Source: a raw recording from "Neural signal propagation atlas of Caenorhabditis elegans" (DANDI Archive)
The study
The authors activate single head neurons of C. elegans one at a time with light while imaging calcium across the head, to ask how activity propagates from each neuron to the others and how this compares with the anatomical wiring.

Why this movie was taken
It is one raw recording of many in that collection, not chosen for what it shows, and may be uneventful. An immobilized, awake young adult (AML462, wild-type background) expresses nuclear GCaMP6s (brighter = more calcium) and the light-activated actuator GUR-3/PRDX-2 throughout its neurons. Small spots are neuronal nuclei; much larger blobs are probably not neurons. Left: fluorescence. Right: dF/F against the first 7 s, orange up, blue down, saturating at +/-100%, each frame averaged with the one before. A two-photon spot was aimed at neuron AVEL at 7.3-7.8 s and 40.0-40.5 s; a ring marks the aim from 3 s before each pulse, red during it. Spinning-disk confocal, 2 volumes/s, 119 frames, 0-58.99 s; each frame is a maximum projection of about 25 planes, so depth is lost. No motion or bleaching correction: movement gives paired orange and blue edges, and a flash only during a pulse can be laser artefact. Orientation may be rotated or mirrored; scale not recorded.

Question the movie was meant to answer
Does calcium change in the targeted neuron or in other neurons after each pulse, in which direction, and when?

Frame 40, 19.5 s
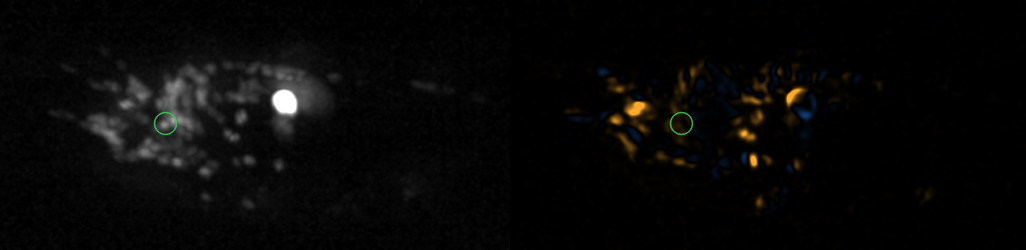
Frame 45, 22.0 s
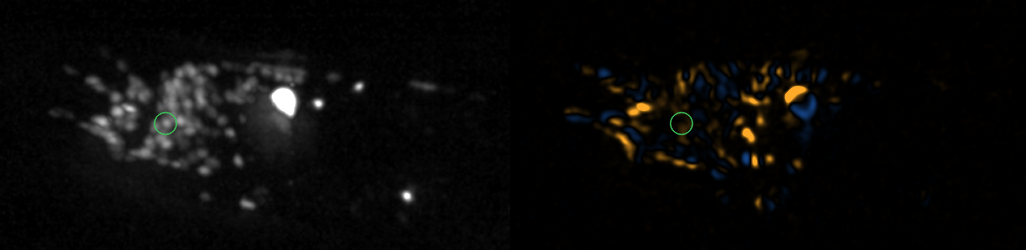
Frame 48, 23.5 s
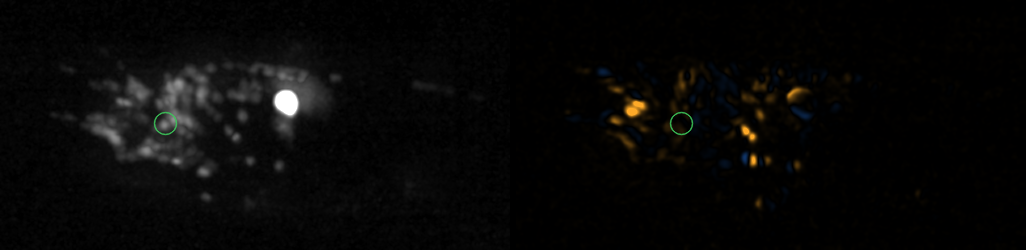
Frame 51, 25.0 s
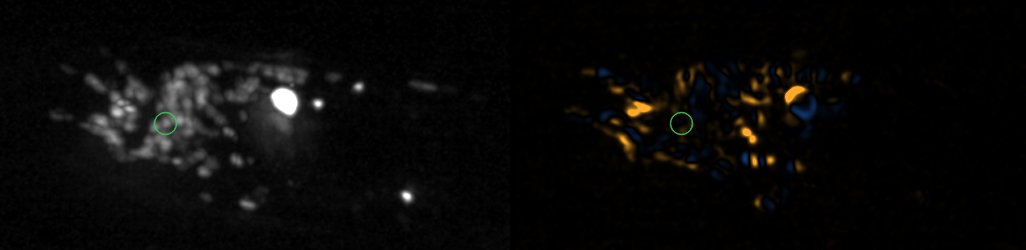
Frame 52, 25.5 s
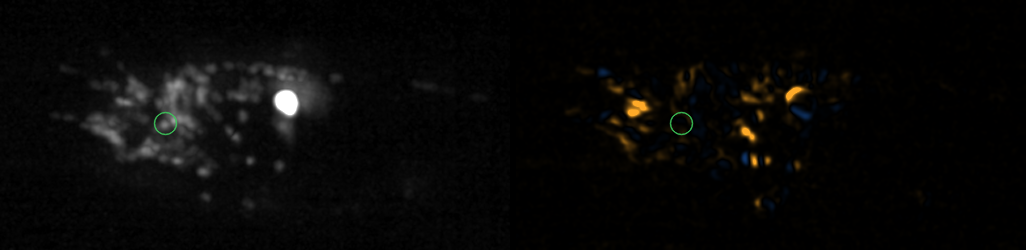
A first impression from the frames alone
Three neurons rise together twice, each time about 10 s after an AVEL pulse. Seen: the group switches on at 17-20 s, declines slowly until about 43 s, then climbs again at 49-53.5 s without gaining matching decreases. The interval between the two rises is close to the interval between pulses. The order differs: the touching nuclei lead or match in the first event, while the neighbour and one touching nucleus lead in the second. Inference: coupling or shared input, timed either by a spontaneous rhythm or by a slow signal from AVEL such as a peptide. Caveat: they were still active before the second pulse.

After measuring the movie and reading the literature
Delayed neuron rise before head-tissue twitching
In one worm, two touching nerve cells and, more weakly, a third brightened around 10 seconds after each of two light pulses to another neuron, alongside a bout of head-tissue twitching, but two pulses in one animal cannot show that the pulses caused it.

Three of three nuclei rise after two of two AVEL pulses, in one worm. That is all the data can claim about this group: with two pulses, no unstimulated control and no cell names, cause is untested.

The touching pair is solid. It climbs to about 3.5 times its starting level after the first pulse, falls to 1.9, and climbs to 4 after the second, half-way at 10.5 and 10.6 s. A fixed window on unregistered frames shows the same in both sweep directions. The neighbour rises modestly, 1.9 and 2.2 times, but is noisier and tracked flux is smaller. The latency is less clean than the title suggests: the first rise begins near 6 s, the second near 9 s. The claimed change in order is unresolved.

Could processing make this? Each frame is a maximum projection without motion correction, and the two sweep directions cover depth differently. That does create false changes: one control nucleus rises more than threefold on odd frames while dimming on even ones. The pair rises in both, so I reject this for the pair, less firmly for the neighbour. Even frames show the pair brighter when still than when displaced, but odd frames do not, so position may add to the size. A 59 s excerpt holds two events only, so it cannot show a spontaneous rhythm.

The group is not alone. AVEL rises at both pulses. Interior tissue is displaced from 4-5 s, an anterior doublet moves and brightens, the pair and neighbour rise, and a sustained twitch bout follows 2-3 s later. Two isolated twitches came before the first main rise, and the broad correlation with motion (0.88) does not show that the cells lead. My inference is a motor-state episode, perhaps pharyngeal pumping, with these cells as part of it. Outer dorsal nuclei and the large body move too, so head muscle remains possible.

Other worms help only in part. Excluding cells at the laser aim, 14 of 16 steps fell 3-12 s after pulses in three animals, against 5.6 expected (p about 0.005, window chosen afterwards). The 10 s delay itself does not repeat: 5 of 16, p 0.15. So late recruitment after pulses is common and not specific to AVEL, and spontaneous timing stays a serious rival.

The nearest paper is the source, which reports visible pumping, brain deformation by pharyngeal contraction, AVE-to-AVA signalling and multi-hop, variable responses. The pharyngeal nervous system connects only through RIP, and pumping needs tonic neural input. What is left as new is one worm's two-event sequence, a lead to check against every AVE pulse in the dataset.

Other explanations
1. Spontaneous bouts that happen to fall after the pulses, about 33%. For: 2 events in 1 worm; pair still 1.6-1.9x before pulse 2; other movies do not share the 10 s delay; onset of the first rise differs (+5.6 against +9.1 s quarter-rise). Against: quiet for 7 s before pulse 1; the paper says very little spontaneous activity at this light level; 14 of 16 steps in other worms follow pulses.
2. Direct slow signal from AVEL to the group (such as a peptide), independent of movement, about 10%. For: similar half-rise both times. Against: displacement and other cells change first.
3. Sensory feedback from the displacement or early twitches, about 10%. For: displacement (both events) and two fast steps (event 1) precede the main rise. Against: main rise precedes the sustained bout.
4. Non-specific laser effect: a version of 'evoked' that I cannot separate; no off-target control.
5. Motion or depth artefact for the whole finding, under 5% for the pair; about 20% for N.

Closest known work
PMC10632145 (opened, passages; nearest): same dataset and method; AVE drives AVA, and M1 stimulation moves neighbouring neurons through pharyngeal contraction. Left as new: one worm in which two AVEL pulses were each followed by a rise of three unnamed nuclei and a twitch bout.
PMC4791602 (opened, passages): pumping depends on tonic and phasic neural input; compatible with neural activity around a bout; no whole-brain imaging and no AVE in what I read.
PMC8989417 (opened, passages): pharyngeal neurons join the rest of the nervous system only through RIP, so an AVE route would be indirect; not an activity study in what I read.
PMC8331187, PMC7347390, PMC5760098 (search abstracts only, not opened): spitting circuit; coupling of motor programs across states; body-muscle silencing reduces pumping.

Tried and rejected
My earlier count of 23 of 25 steps in 'other cells' was wrong: the list included the targeted cells or their close neighbours. It falls to 14 of 16 after exclusion. The step detector also adds about 0.4-2.4 s to the time of an ideal prompt rise, so part of the 3-12 s delay is the method; window and thresholds were chosen after seeing data.
Single-nucleus peak tracking confused the touching nuclei, replaced by aligned, integrated and fixed-window measures. Reader's order change rejected. Whole-frame motion in the five other movies is mostly under 0.4 px, with one slow 2 px drift, so no comparable twitch bout was found; local twitches were not tested there. Ten searches gave no match for AVE-evoked interior or pharyngeal activity; that is limited evidence of absence.

